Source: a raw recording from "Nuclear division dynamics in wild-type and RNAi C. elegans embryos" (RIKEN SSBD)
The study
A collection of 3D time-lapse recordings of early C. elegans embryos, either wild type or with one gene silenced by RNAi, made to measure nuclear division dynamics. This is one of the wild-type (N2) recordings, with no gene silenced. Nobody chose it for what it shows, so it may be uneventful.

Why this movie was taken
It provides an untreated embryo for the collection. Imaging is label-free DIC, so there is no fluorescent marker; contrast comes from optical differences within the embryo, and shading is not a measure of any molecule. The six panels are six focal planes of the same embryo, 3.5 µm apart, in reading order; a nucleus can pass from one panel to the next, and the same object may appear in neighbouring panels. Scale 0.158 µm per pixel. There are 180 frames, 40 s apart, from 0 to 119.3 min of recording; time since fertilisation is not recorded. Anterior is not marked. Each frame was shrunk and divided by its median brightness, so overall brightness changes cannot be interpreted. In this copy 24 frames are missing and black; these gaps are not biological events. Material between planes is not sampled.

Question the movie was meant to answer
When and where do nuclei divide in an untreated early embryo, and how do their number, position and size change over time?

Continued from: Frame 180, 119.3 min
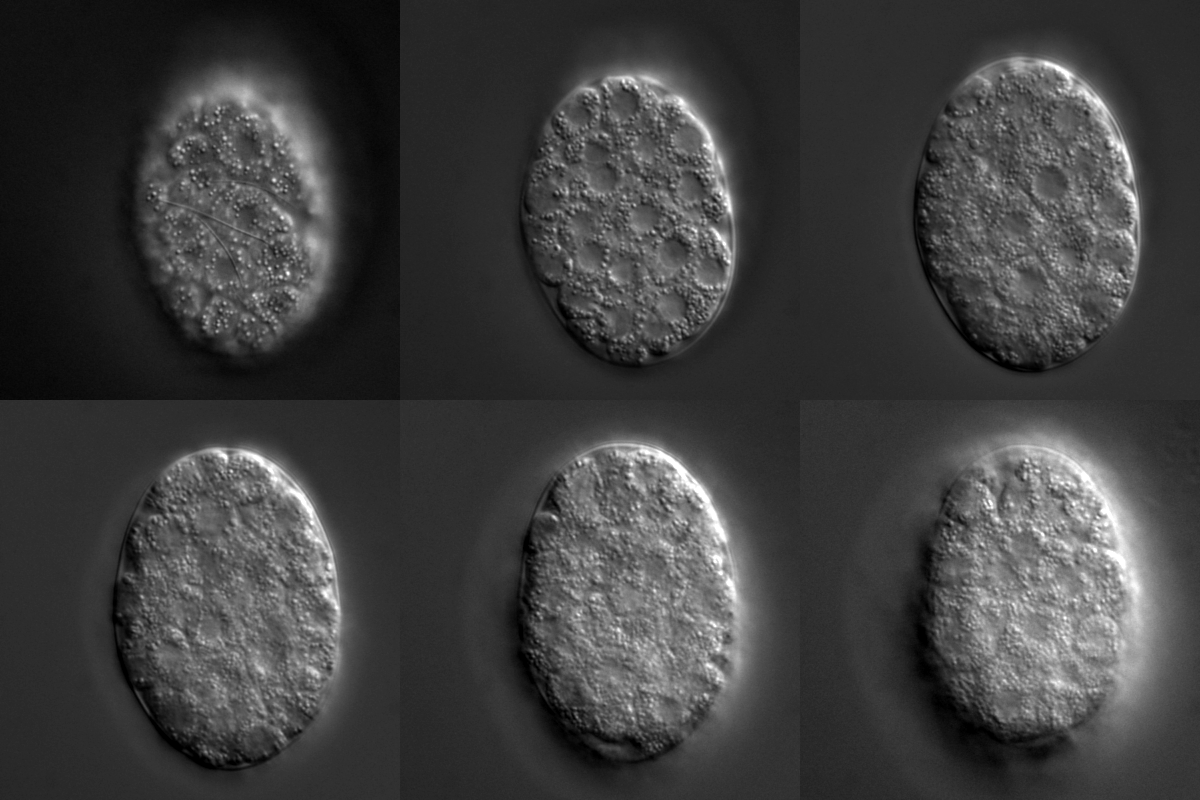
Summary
The zygote cleaves a nearly fixed volume inside its eggshell, and each lineage keeps its own clock. Pronuclei, probably already met, centred by 1.3 min and lost their envelopes by about 2.7 min; cleavage at 5.3-8.0 min produced a larger AB and smaller P1. AB divided first, then P1, giving a rhomboid four-cell embryo by 22.7 min. In other work, PAR polarity sets these size and timing differences.

AB daughters lost their envelopes around 29.3-31.3 min, and later AB rounds began around 46.7-48, 63.3-65, 88-90 and 115-118 min. EMS split at 37-38 min, P2 around 41 min, MS, E and C between about 54 and 60 min, P3 probably by 68 min, and the MS daughters by 77 min. Probable E daughters moved inward from about 74 min, consistent with gastrulation, and neighbours then largely filled the mid-ventral notch; they divided inside at about 97-99 min, followed by the MS granddaughters at about 100-104 min. Nuclei re-formed and swelled after each division but became smaller over successive generations. At 119.3 min the seventh AB round is under way, with probably a little over 50 cells.

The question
The movie answers this partly: clearly to about eight cells, less so afterward. Nuclei number two by 10.0 min, four by 28.0 min and eight by 45.3 min, with AB ahead of EMS and P2. Early spindles reveal division axes: along the embryo in the zygote, P1 and EMS, transverse in AB, and probably through depth in its daughters. Nuclei re-form near new boundaries, then move toward mid-cell (22.7-28.0 min). Their diameter falls from about 6-9 µm at 28.0 min to roughly 4 µm at 119.3 min. AB intervals lengthen from roughly 13 to 27 min. After 65.3 min, crowding, 3.5 µm spacing and missing frames make counts and lineage names estimates; the seventh AB round is caught only in part.

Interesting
First, late AB rounds follow lineage more than position. In the sixth round shallow dorsal and deep lateral nuclei all break down within about 2-3 min (88.0-90.7 min), while nearby MS and E nuclei stay intact; in the seventh, core and ventral nuclei stay crisp while AB-region cells at shallow and deep levels divide (115-119 min). Confidence is moderate, because late cell identities are inferred. Histone-GFP lineage tracing would test it.

Second, ABar and ABpl nuclei shift in opposite directions along the long axis at 41.3-45.3 min, after the skewed AB divisions. A roll about the long axis explains little of this, but a collective tilt of about 20°, mainly about the left-right axis, explains most of it. Whether chiral cortical flows, known in the AB lineage (PMC7394549), drive that turn is open. Confidence in the tilt is moderate, with six nuclei and coarse depth. Membrane and myosin markers with finer sections, plus acute myosin inhibition, could test it.

Third, the probable Ea and Ep nuclei move inward while staying undivided for about 40 min, through the sixth AB round, and divide only once inside. A long interphase might seem to permit ingression, but in other work losing WEE-1.1 shortens the Ea and Ep cycles without blocking gastrulation (PMC4152275), so timing alone is probably not required. The association is moderately sure; its cause is untested here. An E-lineage marker with myosin imaging in normal and short-cycle embryos would show whether constriction itself changes.

